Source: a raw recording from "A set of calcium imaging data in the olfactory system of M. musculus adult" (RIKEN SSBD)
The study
Two-photon calcium imaging in living adult mice, at sensory neuron cell bodies in the nose, their axon terminals in olfactory bulb glomeruli, and mitral/tufted cells. The collection was made to compare activity during nasal airflow (natural breathing, artificial sniffing or continuous flow) and during odors at several dilutions.

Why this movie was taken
It is one odor recording of many, probably the third octylamine trial (the "_3" is not explained). The mouse is tracheotomized; artificial sniffing, one cycle per 0.6 s, is inferred. The indicator is GCaMP3 (brighter when calcium rises), in mitral/tufted cells, inferred to be their dendrites in glomeruli. Odor: octylamine 1:100 (dilution inferred from the file name). Stimulus times were not recorded; onset near 55 s is inferred from signal timing in sampled trials of this series, and offset is not given. Both panels show the same 509 x 509 µm field. Left: fluorescence, lightly smoothed. Right: dF/F against the mean of 48-53 s, blurred; black no change, red +30%, yellow +80%, white +150% or more, blue -25%, cyan -50%. There are 88 frames, 0.429 s apart, each a 3-frame running mean, from 39.9 to 77.3 s of an 81 s recording. No motion or bleaching correction. Single sniffs cannot be resolved; fast flicker or banding may be aliasing.

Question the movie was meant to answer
Does fluorescence in this field change around the inferred odor period and, if so, where, in which direction, when and for how long?

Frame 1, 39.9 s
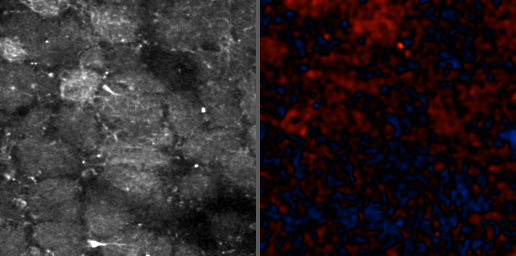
The mitral and tufted cells, the output neurons of the mouse olfactory bulb, appear here mainly as dendrites packed into glomeruli: rounded patches of GCaMP3-labelled neuropil with darker borders. A few patches resolve into a bright meshwork, probably densely labelled dendritic tufts. Two very bright bodies with tapering processes are probably labelled cell bodies, perhaps superficial tufted cells, and the broad dark areas may be vessel shadows or weakly labelled tissue.

From other work, sensory axons carrying the same odorant receptor converge on a glomerulus and release glutamate onto these dendrites, raising their calcium, while local interneurons inhibit them and can silence glomeruli an odor does not drive. Nasal airflow alone can also drive this circuit. Because the mouse is tracheotomized, nasal flow is separated from breathing, and artificial sniffs probably set the rhythm. Octylamine will test which glomeruli are excited or suppressed, and for how long.

Now, about 15 s before the inferred odor onset, the dendrites are near their resting state. Calcium signal differs only weakly and patchily from the later 48-53 s reference, with some neuropil slightly above it and other areas slightly below. Ongoing airflow-driven or spontaneous activity could explain this, but so could slow drift, bleaching or noise. No glomerulus stands out as strongly active.

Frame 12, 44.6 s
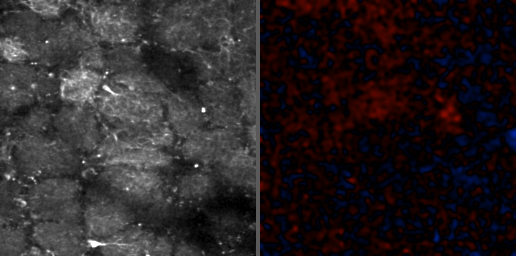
The mitral and tufted cell dendrites stay near rest, with no glomerulus switching on or off during these five seconds. GCaMP3 signal remains slightly above the 48-53 s reference across the large glomeruli in the middle of the field. That weak elevation shifts from moment to moment and spreads across glomerular borders, whereas input through one receptor type should fill a single glomerulus. A small area of neuropil to one side also stays faintly raised, too weakly to call a response.

Part of this wandering is probably airflow-driven. In the neuropil below the central glomerulus and several glomeruli near the field margins, calcium waxes and wanes about every 1.5 s, the beat expected when a 0.6 s sniff is sampled at this frame rate. The bands therefore need not be activity spreading between glomeruli. In other work, blocking one nostril lowers resting glomerular calcium [PMC13116878], so airflow can set such a baseline. A spot at the field edge stays slightly low throughout; the tissue does not measurably shift, so low ongoing activity or drift is more likely than movement. An octylamine response will have to exceed this fluctuation and follow glomerular outlines.

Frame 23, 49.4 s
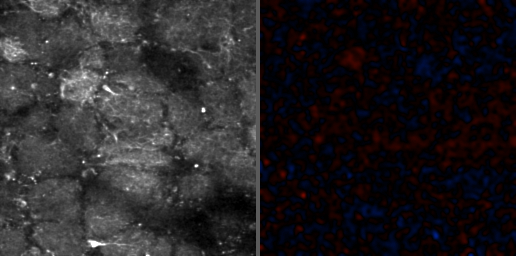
The mitral and tufted cells are still in their pre-odor state, but one small patch of dendrites stands out. The faint rise beside the large central glomerulus, present since the first frames at about +5%, strengthens to a peak near +8% at 45.1-45.9 s, then fades to the level of its surroundings by 47.6 s. It stays in place and fills one glomerulus while the tissue does not measurably shift, so it is probably a real calcium rise shared by that glomerulus's dendrites. Its slow swell lacks the sniff beat seen in other glomeruli, which favours spontaneous activity over direct airflow drive.

A small glomerulus next to the brightest tuft lies below reference from 45.5 to 46.8 s and slightly above it at 49.4 s. Its earlier dip need not be inhibition: activity within the 48-53 s window would raise its own reference. The central elevation also fades, but the overall quiet now is partly built in, because this window defines zero. Octylamine must exceed these sporadic events.

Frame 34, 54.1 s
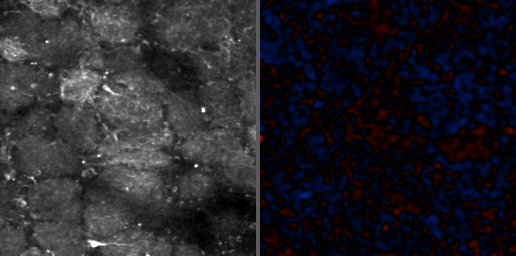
The mitral and tufted cells still show baseline activity, but some of it now arises glomerulus by glomerulus. Dendrites in the glomerulus near the top of the field rise faintly at 51.9 s. At 52.4 s the large glomerulus beside the brightest tuft fills more clearly, still below about +30%, then fades by 53.2 s and is largely lost by 54.1 s. This suggests brief shared input to one glomerulus's dendrites, spontaneous or airflow-driven, although slow sampling of sniff-locked activity could create the apparent order between neighbours.

The small glomerulus by the tuft falls from above reference at 49.4 s to below it at 51.1 s, so its earlier dip fits ongoing fluctuation better than sustained inhibition.

At 54.1 s a glomerulus on the far side of the central group, slightly low at 53.2 s, is faintly raised. This precedes the inferred onset and is too weak to attribute to octylamine. Since baseline events can also fill glomeruli, matching an outline is not enough; an odor response must be stronger or last longer.

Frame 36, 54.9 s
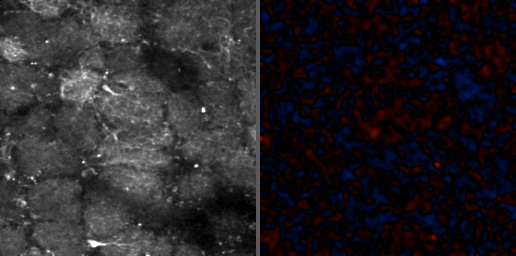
The mitral and tufted cells have reached the inferred octylamine onset without a clear odor response. In the far-side glomerulus, the faint calcium rise of 54.1 s breaks up by 54.5 s and is gone by 54.9 s, so it was another brief baseline event. Dendrites in the large central glomerulus beside the brightest tuft stay within about 2% of reference, no more than ordinary baseline fluctuation and less than the same glomerulus reached at 52.4 s. There is no sign yet that odor-driven input has arrived.

Above the far-side glomerulus, a patch of neuropil stays about 3% below reference. It has been equally low since about 52 s and does not deepen here, so it cannot be a response to the odor; slightly lower ongoing activity or slow drift would explain it. The network is therefore still at its airflow-driven and spontaneous baseline, and octylamine has yet to act.

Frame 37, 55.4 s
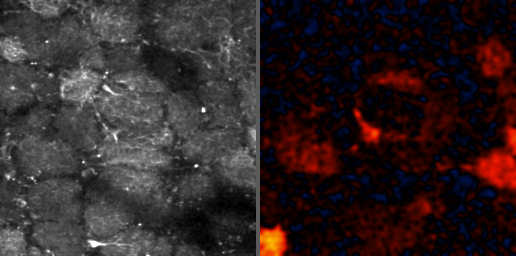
The mitral and tufted cells now respond, almost certainly to octylamine: within one frame, dendrites in several separated glomeruli raise their calcium together. The corner glomerulus leads at roughly +55%, the one at the far edge approaches +30%, and weaker rises of about +12% fill a glomerulus on the opposite side, another above the far-edge one, and the cap of the central group. Both strongest glomeruli also brighten in the raw GCaMP3 signal. This exceeds the baseline events in size and synchrony, as expected if octylamine activates several receptor types and their axons release glutamate onto separate tufts. Frame averaging blurs the onset, so differences in strength need not mean order.

A tapering cell-like body and its process beside the large central glomerulus also light up, possibly a tufted cell. That glomerulus's interior stays at its baseline level while the cap above it rises, so the two probably receive different receptor input. The low patch shrinks rather than deepens, giving no support for odor-driven inhibition there.

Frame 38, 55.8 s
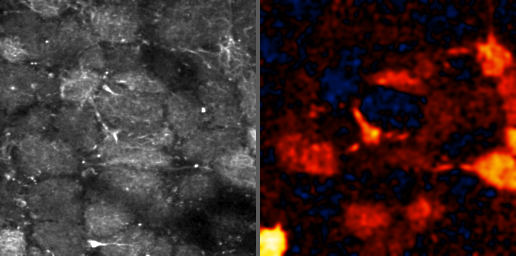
The mitral and tufted cells strengthen their response to octylamine, while two neighbouring glomeruli begin to fall. Dendrites in the corner glomerulus pass +80%, those at the far edge exceed +50%, and the glomerulus above the latter, the cap and the opposite-side glomerulus also climb. Two lower glomeruli now stand out from a diffuse rise. The same sites gain calcium without spreading outward, which fits continuing receptor-specific input, although frame averaging stretches the climb.

The tapering cell-like body brightens further, and thin processes light up next to the far-edge and upper glomeruli. These are probably dendrites of responding cells, carrying calcium outside the tufts.

The brightest tuft's glomerulus and the large central one drop slightly below reference, with a sharp border against the excited cap. Interneurons driven by active glomeruli could be suppressing them. However, the central glomerulus was active within the reference window, so losing that baseline activity could also produce a dip; persistence would favour inhibition.

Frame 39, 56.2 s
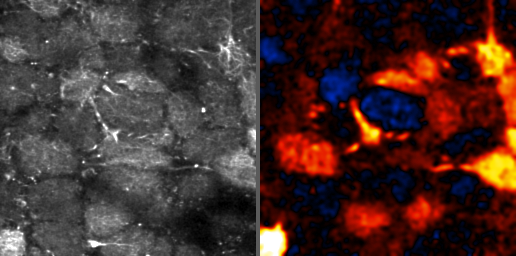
The mitral and tufted cell network is now separating into excited and suppressed glomeruli. Dendrites in the corner glomerulus reach the +150% ceiling of the scale, so their true peak may be higher, and the far-edge and upper glomeruli reach about +70-75%. A small round glomerulus beside the cap, barely raised at 55.8 s, now fills its outline, while one next to the large central glomerulus rises weakly. The opposite-side and two lower glomeruli gain little, so input or its build-up probably differs between receptor types.

The falls deepen at the same time: the large central glomerulus and the brightest tuft's glomerulus are now low across nearly their whole outlines, and a small bright one at the opposite field edge joins them. Because these falls are glomerulus-specific and coincide with the odor response, general bleaching is unlikely. Interneurons recruited by octylamine probably contribute, quieting airflow-driven activity, though reduced sensory input could do the same. The sustained central dip makes the mere end of a brief baseline event less convincing.

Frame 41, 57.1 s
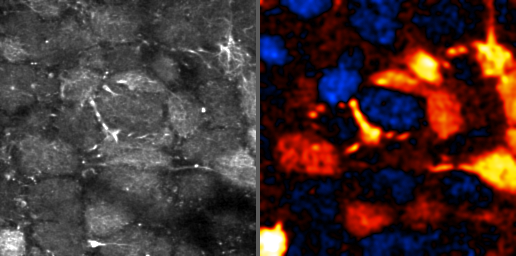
The mitral and tufted cell response to octylamine is diverging in time as well as in sign. The early glomeruli have nearly levelled off, while two late ones keep climbing: dendrites in the small round glomerulus beside the cap rise from roughly +40% to above +100%, and the one flanking the large central glomerulus fills to a sharp outline and also brightens in raw GCaMP3. Their delay could reflect lower receptor sensitivity as odor builds up over successive sniffs, or slower local excitation. One of the two lower glomeruli fades while its neighbour holds, so its drive is brief or is being curtailed.

Suppression also widens: glomeruli near the top of the field fall below reference by 57.1 s, and the brightest tuft's glomerulus deepens, while the central one stays low. This delayed recruitment fits spreading interneuron inhibition, though lost airflow-driven input remains possible. The tapering cell's process brightens right beside these quiet glomeruli, so its excitation probably comes from elsewhere.

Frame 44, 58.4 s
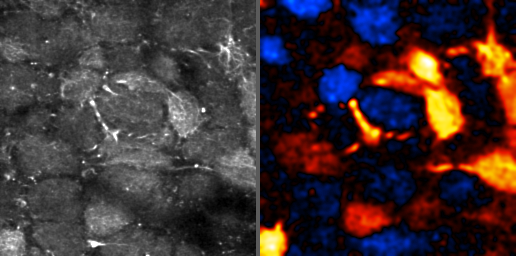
The mitral and tufted cell response is shifting from early to late glomeruli, while suppression holds. Dendrites in the glomerulus flanking the large central one double their calcium signal, from roughly +40% to +80-100%, and stand out in raw GCaMP3. Meanwhile the corner glomerulus drops from its +150% peak, the far-edge one dims slightly, and the opposite-side one loses about half its rise. Opposite changes at the same moment make a simple end of odor delivery unlikely. The early decline may reflect receptor adaptation or feedback inhibition of axon terminals, known in this circuit; the late climb may reflect slower, weaker input accumulating.

A small glomerulus just above the suppressed one at the tapering process's tip moves steadily from below reference to slightly above it. Late excitation could be overtaking inhibition, though a baseline event is still possible. Its large neighbour and the central glomerulus remain low, and one near the top deepens, so their suppression has now outlasted the brief baseline events.

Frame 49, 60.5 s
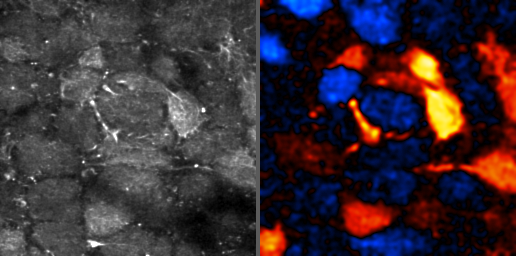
The mitral and tufted cell response is narrowing as the early glomeruli adapt and the late ones take over. Dendrites in the corner glomerulus fall from above +100% to about +50%, those in the glomerulus above the far-edge one lose more than half their rise, the cap fades, and the opposite-side glomerulus nears reference. This decline is gradual over two seconds, so excitatory drive is probably waning. In other recordings of bulb glomeruli, habituation after a 30 s odor came mainly from the sensory neurons in the nose [PMC4585128]; presynaptic inhibition remains possible. The glomerulus flanking the large central one peaks near +90% at 59.2 s, and the round one beside the cap slips from its peak, so odor is probably still present or lingering.

The small glomerulus above the suppressed one climbs to about +35-40%, fills its outline and brightens in raw GCaMP3. Its sustained rise favours late odor-driven excitation over the baseline event left open earlier.

The suppressed glomeruli stay low even as the early excitation fades, so inhibition does not simply follow those glomeruli. Below the central glomerulus, the lower patch of neuropil, slipping since about 57 s, reaches -6%, while the band above it, briefly raised at odor onset, now also falls below reference. Wider inhibition or loss of airflow-driven input could explain both.

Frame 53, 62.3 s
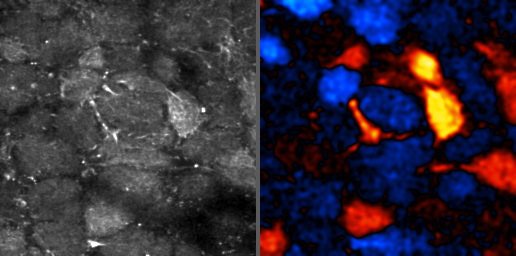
The mitral and tufted cell response now rests mainly on the two late glomeruli, while the early ones keep decaying. Dendrites in the glomerulus flanking the large central one, just past their peak, ease from about +84% to +73%, and the round one beside the cap falls in parallel, from about +86% to +76%. The corner glomerulus drops from about +50% to near +30%, and the far-edge one, the one above it and the cap dim steadily. The late glomeruli thus decay too, but far more slowly, so excitation still reaches their tufts well, with adaptation or presynaptic inhibition probably acting unequally; GCaMP3's slow decay cannot explain the difference alone. The small glomerulus above the suppressed one has stopped climbing and slips to about +26%, so its late excitation was modest.

The strongly suppressed glomeruli barely change, but weak dips spread through neuropil below the central glomerulus and between the flanking and far-edge ones. Wider interneuron inhibition is possible; because these dips are shallow and cross glomerular borders, drift or loss of baseline drive could also contribute.

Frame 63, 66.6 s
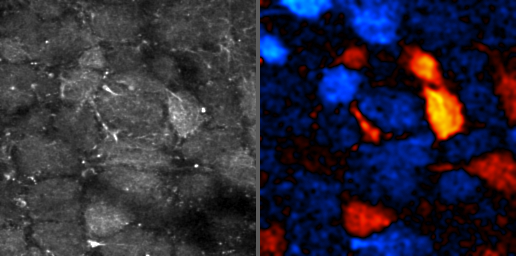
The late-responding mitral and tufted cells are now losing excitation too, so the octylamine response is declining at nearly every excited site. Dendrites in the round glomerulus beside the cap fall faster, their mean rise dropping from about +76% to near +47%, than those flanking the large central glomerulus, which ease from +73% to +60%. The cap is almost back to reference by 65.3 s, the corner glomerulus is down to about +15%, and the small late glomerulus above the suppressed one dims. The tapering cell also weakens, first losing signal at the tip of its process. The persistent lower glomerulus barely changes.

This decay runs over seconds with no common break, so it does not mark an odor offset. Receptor adaptation, presynaptic inhibition or slowly clearing odor could each contribute.

The suppressed glomeruli show no recovery: the central one stays near -12%, and those at the margins sink a few percent further. They have also lost the slow beat, probably sniff-driven, that they carried before the odor, whereas the flanking and lower glomeruli now carry it strongly. Octylamine therefore seems to have shifted sniff-locked drive from one set of glomeruli to another, whether interneurons silence the first set or its sensory input falls.

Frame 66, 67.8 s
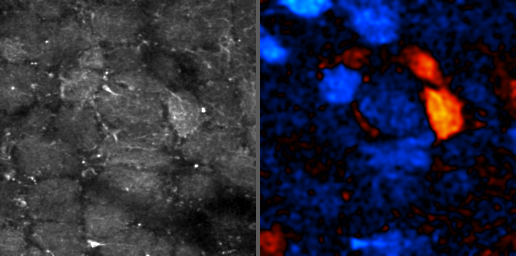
The mitral and tufted cells lose excitation abruptly at several sites together, the first common break since the gradual decline began. Between 67.0 and 67.8 s, dendrites in the lower glomerulus that had held above +20% return to about reference and dim in raw GCaMP3. The far-edge glomerulus and its adjoining process nearly vanish, the tapering cell loses most of its signal, and the round glomerulus beside the cap falls from about +45% to +30%. Because frame averaging stretches a sudden fall, the underlying loss of input may be quicker still. This synchrony suggests the end of octylamine delivery, about 12 s after the inferred onset. Two sister trials of the same odor break at the same moment, which fits a timed stimulus better than a spontaneous network-wide drop in excitation.

The flanking glomerulus eases only to about +50%, and the corner one stays near +14%. Residual odor, sustained local excitation or slow calcium clearance could outlast the shared drive there. The strongly suppressed glomeruli neither recover nor rebound, so inhibition or reduced airflow-driven input probably persists; their steadiness also argues against a general focus shift.

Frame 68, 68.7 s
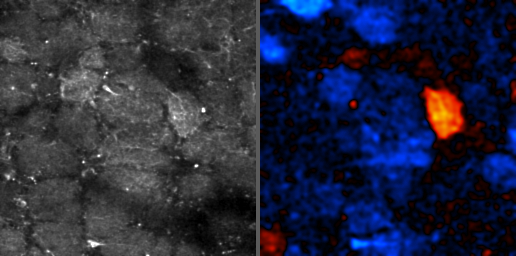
The mitral and tufted cells are continuing the shutdown that began near 67.4 s, and several sites that have just lost excitation now fall through reference. Dendrites in the lower glomerulus that held through the odor drop to about -13%, the far-edge glomerulus to -14%, and the tapering cell body to -17%. These undershoots show loss of baseline activity as well as of odor drive; adapted sensory neurons that no longer follow airflow, or inhibition outlasting the excitation, could each produce them. A spot at the tip of the tapering process instead brightens slightly.

The two late glomeruli part ways. The round one beside the cap collapses from about +30% to barely above reference in 0.9 s, while the flanking one holds near +50%. Since the neighbour's signal can fall this fast, slow indicator decay alone is a weak explanation for the plateau; lingering octylamine at a sensitive receptor or sustained local excitation is more likely. The corner glomerulus also persists weakly.

Suppression in the brightest tuft's glomerulus eases from -25% to -16%, its first clear step toward recovery, whereas the deepest dips at the field margins stay. Inhibition or reduced airflow-driven input is therefore probably lifting glomerulus by glomerulus, and this mixture supports odor offset over a field-wide focus shift.

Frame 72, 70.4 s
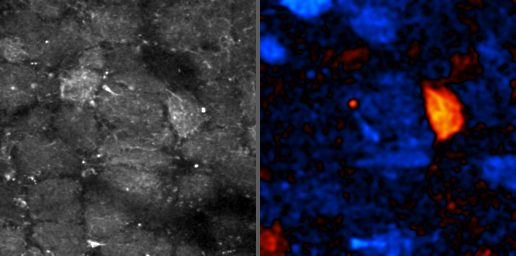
The mitral and tufted cells are settling into an after-response in which one glomerulus stays excited while another escapes suppression. Dendrites in the flanking glomerulus average about +50%, with a brief swing to +58% at 69.6 s and no net decline, about 3 s after the synchronous drop, so they must still be receiving excitation; indicator decay alone would show a fall. Residual octylamine on a sensitive receptor is a plausible source, as is sustained local excitation. The corner glomerulus also persists, near +15%, while the small late one above the brightest tuft fades toward reference and the round one beside the cap is back at it. At the tip of the tapering process a compact spot peaks near +28% at 70.0 s while the body and nearby process stay dim, perhaps a short local calcium rise in that dendrite or in another process crossing there.

The brightest tuft's glomerulus climbs from -13% at 69.1 s to about baseline by 70.4 s and brightens in raw GCaMP3, suggesting inhibition is lifting or airflow-driven input is returning. It does not yet overshoot. The lower glomerulus also recovers, from -13% to -5%. The margin glomeruli stay low and the central dip remains shallow, so recovery is local. A faint rise beyond the cap is no larger than baseline events.

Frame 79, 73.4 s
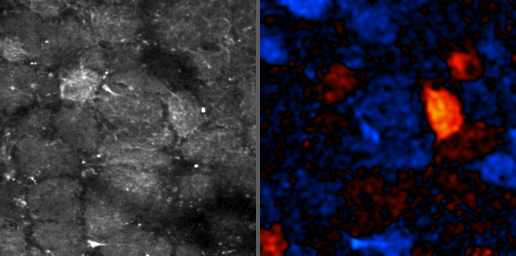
The mitral and tufted cells are moving from recovery to modest overshoot in several glomeruli, while the strongest after-response persists. Dendrites in the brightest tuft's glomerulus, back at baseline at 70.4 s, rise weakly above it by 72.6 s and stay there, and raw GCaMP3 brightens too. Release from inhibition or returning airflow-driven input could explain this, although the small overshoot is within the range of baseline events.

The faint rise beyond the cap grows steadily, from about +5% at 70.4 s to a mean of +18%, and about +30% at its core, by 73.4 s. It now looks like genuine delayed excitation, perhaps rebound or disinhibition, in a glomerulus that octylamine barely moved. Neuropil bordering the flanking glomerulus fills weakly from 71.3 s, and a broader patch below the central glomerulus goes from slightly low to slightly high by 72.6 s; the latter is too diffuse to assign to one receptor input. The small late glomerulus above the brightest tuft does the reverse, falling to about -8% as its neighbour rises.

The flanking glomerulus stays at roughly +40-50% and the corner one near +17%, so their excitation continues. The margin glomeruli remain low but are recovering slowly, the deepest from -31% to -22%, so inhibition or reduced drive is lifting at different rates.

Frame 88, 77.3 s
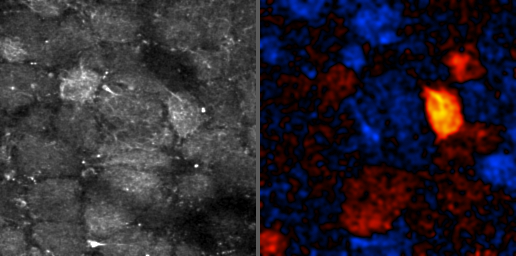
The mitral and tufted cells end the movie without returning to rest: late excitation persists or grows while suppression lifts unevenly. Dendrites in the flanking glomerulus swing between about +37% and a mean of +55% at 77.3 s, some 10 s after the synchronous drop. These swings carry the roughly 1.5 s beat expected from slowly sampled sniffs, which this glomerulus lacked before the odor, so the last upturn is probably one of them. Each sniff apparently still excites these dendrites, which favours residual octylamine on a sensitive receptor over purely self-sustained local excitation, though heightened responsiveness to airflow is possible.

The rise below the central glomerulus sharpens from 76.0 s into a bounded patch spanning two neighbouring glomeruli. Its stronger lower end, near +15%, is the lower glomerulus that octylamine excited and that undershot at 68.7 s, while its upper part was weakly low during the odor. Release from shared inhibition or returning airflow drive is plausible. The central glomerulus stays low right beside it, arguing against a local focus shift.

The small bright glomerulus at the field edge and the deepest one at the margin keep recovering, while another near the top slips back slightly. The small late glomerulus above the brightest tuft sinks to about -15%, and the far-edge glomerulus and tapering cell stay near -17%, so some excited sites end suppressed. Octylamine's effects thus outlast its apparent delivery in both directions, though slow drift may contribute to the weaker changes.

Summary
Mitral and tufted cells receive receptor-specific sensory input through dendrites in glomeruli, while interneurons can inhibit those glomeruli. From 39.9 to 54.9 s, these dendrites showed only weak calcium fluctuations; in some glomeruli these carried a slow beat that fits undersampled sniffs, so airflow was probably driving them. At 55.4 s several separated glomeruli rose together, almost certainly to octylamine. The corner glomerulus reached the +150% ceiling of the scale by 56.2 s, while the large central glomerulus, the brightest tuft's glomerulus and others fell below reference.

The response then changed over time. Early glomeruli declined from about 57-58 s, probably through adaptation or presynaptic inhibition, while a small round glomerulus peaked at 58.0 s and the flanking one at 59.2 s before slow declines. Several sites lost excitation together at 67.0-67.8 s, suggesting odor offset. The round glomerulus collapsed by 68.7 s, and the far-edge glomerulus, the lower one and the tapering cell fell below reference, but the flanking one persisted at about +40-55% to the end. Suppression lifted unevenly: the brightest tuft's glomerulus passed slightly above reference by 72.6 s, the margins recovered partly, and the central one stayed low.

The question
Yes: calcium changes around the inferred odor period, in both directions and glomerulus by glomerulus. Activity is near baseline at 54.9 s; increases begin at 55.4 s, and clear decreases develop from 55.8 to 57.1 s. The 58.4 s frame shows both, with excited and suppressed neighbours sharing sharp borders, which bleaching or a focus shift would not readily produce. Most increases fade by 67.8-68.7 s, but the flanking and corner glomeruli and several dips last to the end at 77.3 s. The movie clearly answers whether, where and in which direction. It answers timing only partly: stimulus times are inferred, three-frame averaging blurs onsets, some responses outlast the recording, and drift clouds weak late changes. Two sister trials of octylamine in the same field repeat the map, its signs, the onset and the common fall near 67.4 s, so the pattern is reproducible here; no odor-free trial was available.

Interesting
1. The flanking glomerulus starts late, outlasts the common drop at 67.8 s and ends with the sniff-like beat that it lacked before the odor. The persistence is clear; the beat makes lingering odor sampled by each sniff likelier than purely local excitation, but does not prove it. Measuring odor concentration in the nose while imaging axon terminals and dendrites together would separate them.

2. The suppressed glomeruli are mostly those that carried the sniff-like beat before the odor, and they lose it during suppression. I am confident in the selectivity and in the loss of the beat, and in the brightest tuft's reversal, but unsure whether inhibition or reduced sensory input removes it. Silencing periglomerular or short-axon cells, and repeating with sniffing stopped, would test this.

3. The tapering cell and its process light up beside suppressed glomeruli at 58.4 s, lose most signal by 67.8 s and lie below reference from 68.7 s; the process tip alone brightens briefly near 70 s. Its drive may come from another glomerulus, or it may escape local inhibition. The response is clear; its identity as a tufted cell is a guess. Single-cell dye filling with three-dimensional tracing, then imaging its parent glomerulus, would decide.

